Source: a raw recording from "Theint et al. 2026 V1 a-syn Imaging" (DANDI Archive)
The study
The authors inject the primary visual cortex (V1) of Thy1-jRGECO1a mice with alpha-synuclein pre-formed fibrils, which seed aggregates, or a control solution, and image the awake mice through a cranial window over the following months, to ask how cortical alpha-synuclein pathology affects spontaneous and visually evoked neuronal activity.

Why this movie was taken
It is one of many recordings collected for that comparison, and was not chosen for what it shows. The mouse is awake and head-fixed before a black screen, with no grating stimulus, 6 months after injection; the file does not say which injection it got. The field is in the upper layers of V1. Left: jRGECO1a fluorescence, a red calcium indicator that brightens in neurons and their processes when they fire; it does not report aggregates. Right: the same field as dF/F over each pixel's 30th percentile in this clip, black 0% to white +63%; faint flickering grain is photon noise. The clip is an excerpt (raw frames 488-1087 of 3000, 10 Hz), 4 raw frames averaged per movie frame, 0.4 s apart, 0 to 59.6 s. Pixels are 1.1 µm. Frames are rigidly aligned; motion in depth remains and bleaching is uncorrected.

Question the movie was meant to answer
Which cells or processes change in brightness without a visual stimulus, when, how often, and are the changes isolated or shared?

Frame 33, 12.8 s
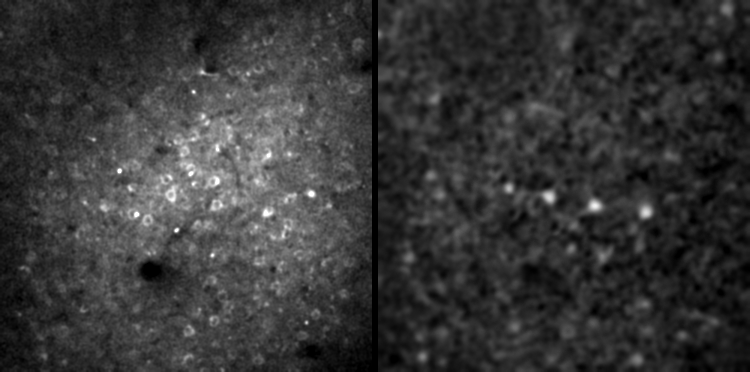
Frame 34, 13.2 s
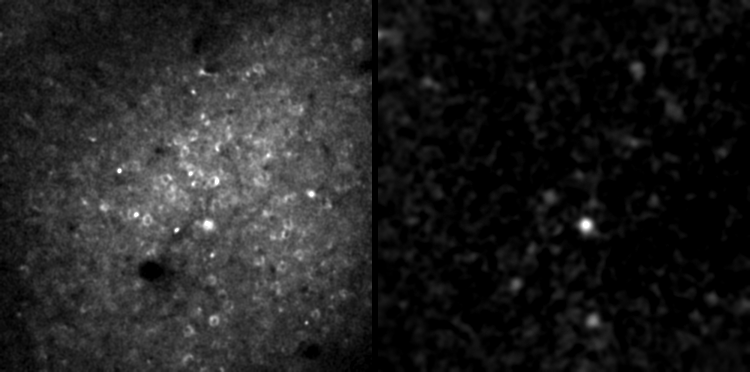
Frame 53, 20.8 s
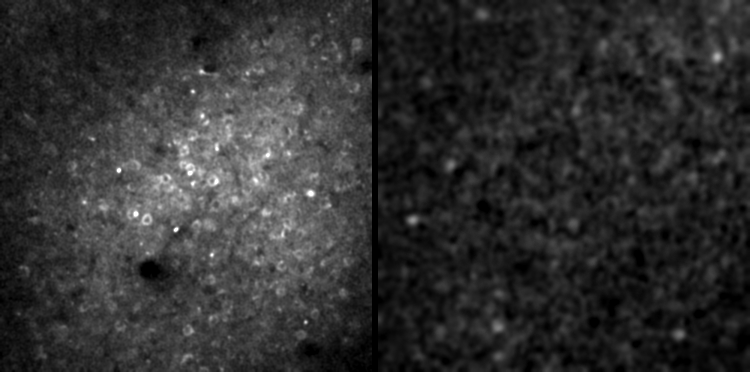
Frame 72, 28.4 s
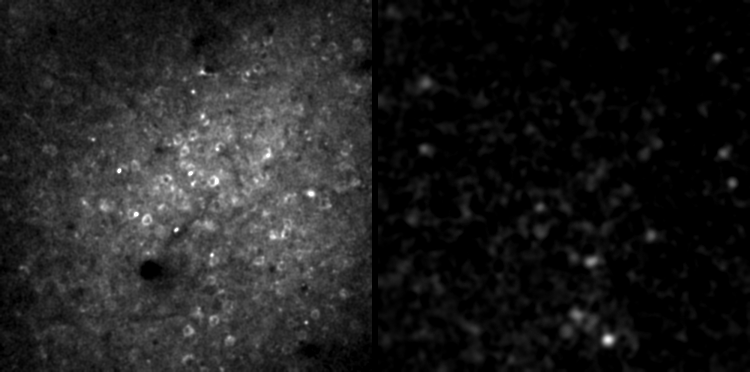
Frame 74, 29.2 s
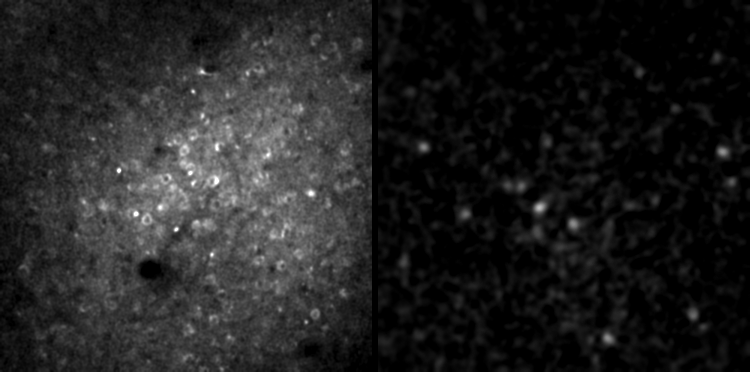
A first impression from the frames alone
The same site right of the central cluster brightens at the start of three separate depth shifts and then fades while the tissue is still displaced. Seen in the frames: one site is strongly bright at 12.8, 29.6 and 50.0 s, each time as the plane shifts. Its lower-left neighbour is bright with it at 29.6 and 50.0 s and is also raised without a large shift at 1.6, 4.8, 18.4 and 28.8 s. After 29.6 and 50.0 s the main site loses about half its rise within 0.4 s although the plane does not return. Inference: one explanation is mechanical, with each movement bringing the same deeper or shallower cell through focus. The other is physiological, a neuron that fires at movement onset. Decay without return of the plane favours some real firing. The notes judge these appearances one by one and do not identify the repeated site.

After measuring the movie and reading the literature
One neuron fires as the tissue shifts
One nerve cell in a mouse's visual cortex lit up as the imaged tissue began two large depth movements and one small one, and focus change does not explain it in any of the three, but it also fired at other times, its link to movement rests on few events, and movement-linked firing is already known.

First, what could not be tested: no running, face or pupil record exists in the file, and neither a z-stack nor the 10 Hz frames were available. Movement onset is therefore untested.

A small ring-shaped neuron right of the central cluster brightens on 3 of 3 named occasions, by 62%, 74% and 75%, while its surroundings rise 11-18%. It is mostly dark again within 0.8 s, as expected of a calcium transient. Its lower-left neighbour joins at 29.6 and 50.0 s but is active at many other times.

Two of the three depth shifts are large and sustained. They predict each other from separate stretches of recording, even in pixels without cells. The third, at 12.8 s, is small and brief. After the two large ones the plane stays displaced while the cell returns to baseline, as the reader said.

Focus change does not explain any of the three events. The cell body is visible in both planes, five to eight times fainter over surround than in events. At matched depth it is usually at baseline: above 0.25 in 2-4 of 32-52 frames. Depth does not predict its brightness. Against this reading, displacement was already 17-70% complete in the bright frames, so the cell cannot be said to fire first.

Coupling to shifts is less secure. Four of the five largest upward steps have a transient within one frame, but the cell also fires at 7.6, 31.6, 52.8 and 55.2 s and is silent at 4.8 s. Corrected over 268 sites, the result depends on the choice: 0.014 and about 0 for the weakest event at two and three steps, 0.133 and 0.084 for the mean event, 0.252 at three steps of either sign. It ranks tenth by correlation with step size. In a gratings movie of the same field the cell has no event over 0.25 and nothing at the four largest steps. Other movies show step-locked cells weakly and inconsistently.

Processing: averaging four frames could hide an excursion shorter than 0.4 s; clipping affects 7 and 2 of 113 pixels and only lowers two peaks. The one-minute excerpt gives only two large shifts and limits every test. No projection is involved.

The likeliest account is ordinary spontaneous firing, perhaps partly tied to movement. The nearest opened paper reports locomotion-responsive excitatory V1 cells in darkness (28%, PMC5030095). What remains new is one example in one cell. The source paper could not be opened, and the injection is unknown, so nothing bears on alpha-synuclein. The use is methodological: coincidence with a focus shift alone does not make a transient an artefact.

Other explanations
1. Mechanical focus change. For: coincidence with shifts, and displacement already under way in the bright frames (17-70% done); A,z correlation 0.35. Against: baseline brightness at matched depth, in-focus soma in both planes, return to baseline while displaced. About 3%.
2. A depth excursion shorter than one 0.4 s averaged frame. For: cannot be excluded without raw frames. Against: same ring outline each time, a five- to eightfold ring contrast, and an event at 7.6 s with no upward step. About 2%.
3. Real firing coinciding by chance. For: 8 events in a minute, silence at the 4.8 s step and at steps in rec_16235703, fragile corrected tests. Against: A's own circular-shift p about 0 at two to four upward steps, although A was picked by eye for this. About 50%.
4. Field-wide brightness. For: mean field up 8%, 14% and 10%; 9, 9 and 8 ROIs active at frames 75, 76 and 126 against a median of 3. Against as sole cause: ring rise only 0.11-0.18. It suggests the two large events are shared; at 12.8 s only 5 ROIs are active.

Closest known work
Nearest: PMC5030095 (opened by passages), Pakan et al. 2016. Same: excitatory V1 cells that respond to locomotion without visual stimulus (28% in darkness, 47% with stimulation). Different: measured running, GCaMP6f; here only tissue shift is seen.
PMC7318612 (opened by passages), Ryan et al. 2020: z-motion in mouse V1 in behaving mice and its correction; it notes that boutons are far more affected than large structures. Different: a reference volume and synapses.
PMC5946730 (opened by passages), Dipoppa et al. 2018: locomotion has little overall effect on pyramidal baseline in darkness.
PMC8643497 and PMC6181368 (openings only): alpha-synuclein seeding with in vivo imaging; the Thy1-jRGECO1a mouse.
Left as new: one unexplained example, no new principle.

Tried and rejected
Similarity to the median frame as a depth measure: mixed with lateral jitter. First components without removing lateral shift: dominated by jitter. Test on reader-chosen frames: circular; replaced by ranked steps. Displacement-map comparison in a check failed: 0.23 against a control of 0.27 that shared a reference epoch; replaced by cross-validated templates. A check used upward steps for the main movie but both signs for the others; rerun in a check, where both signs weaken the result. My earlier wording that A fires 0.8-2 s before the displacement, and that 15.6 s has no step, is withdrawn. Components may carry some activity: in rec_16235703 the second is periodic at about the 4 s grating cycle.

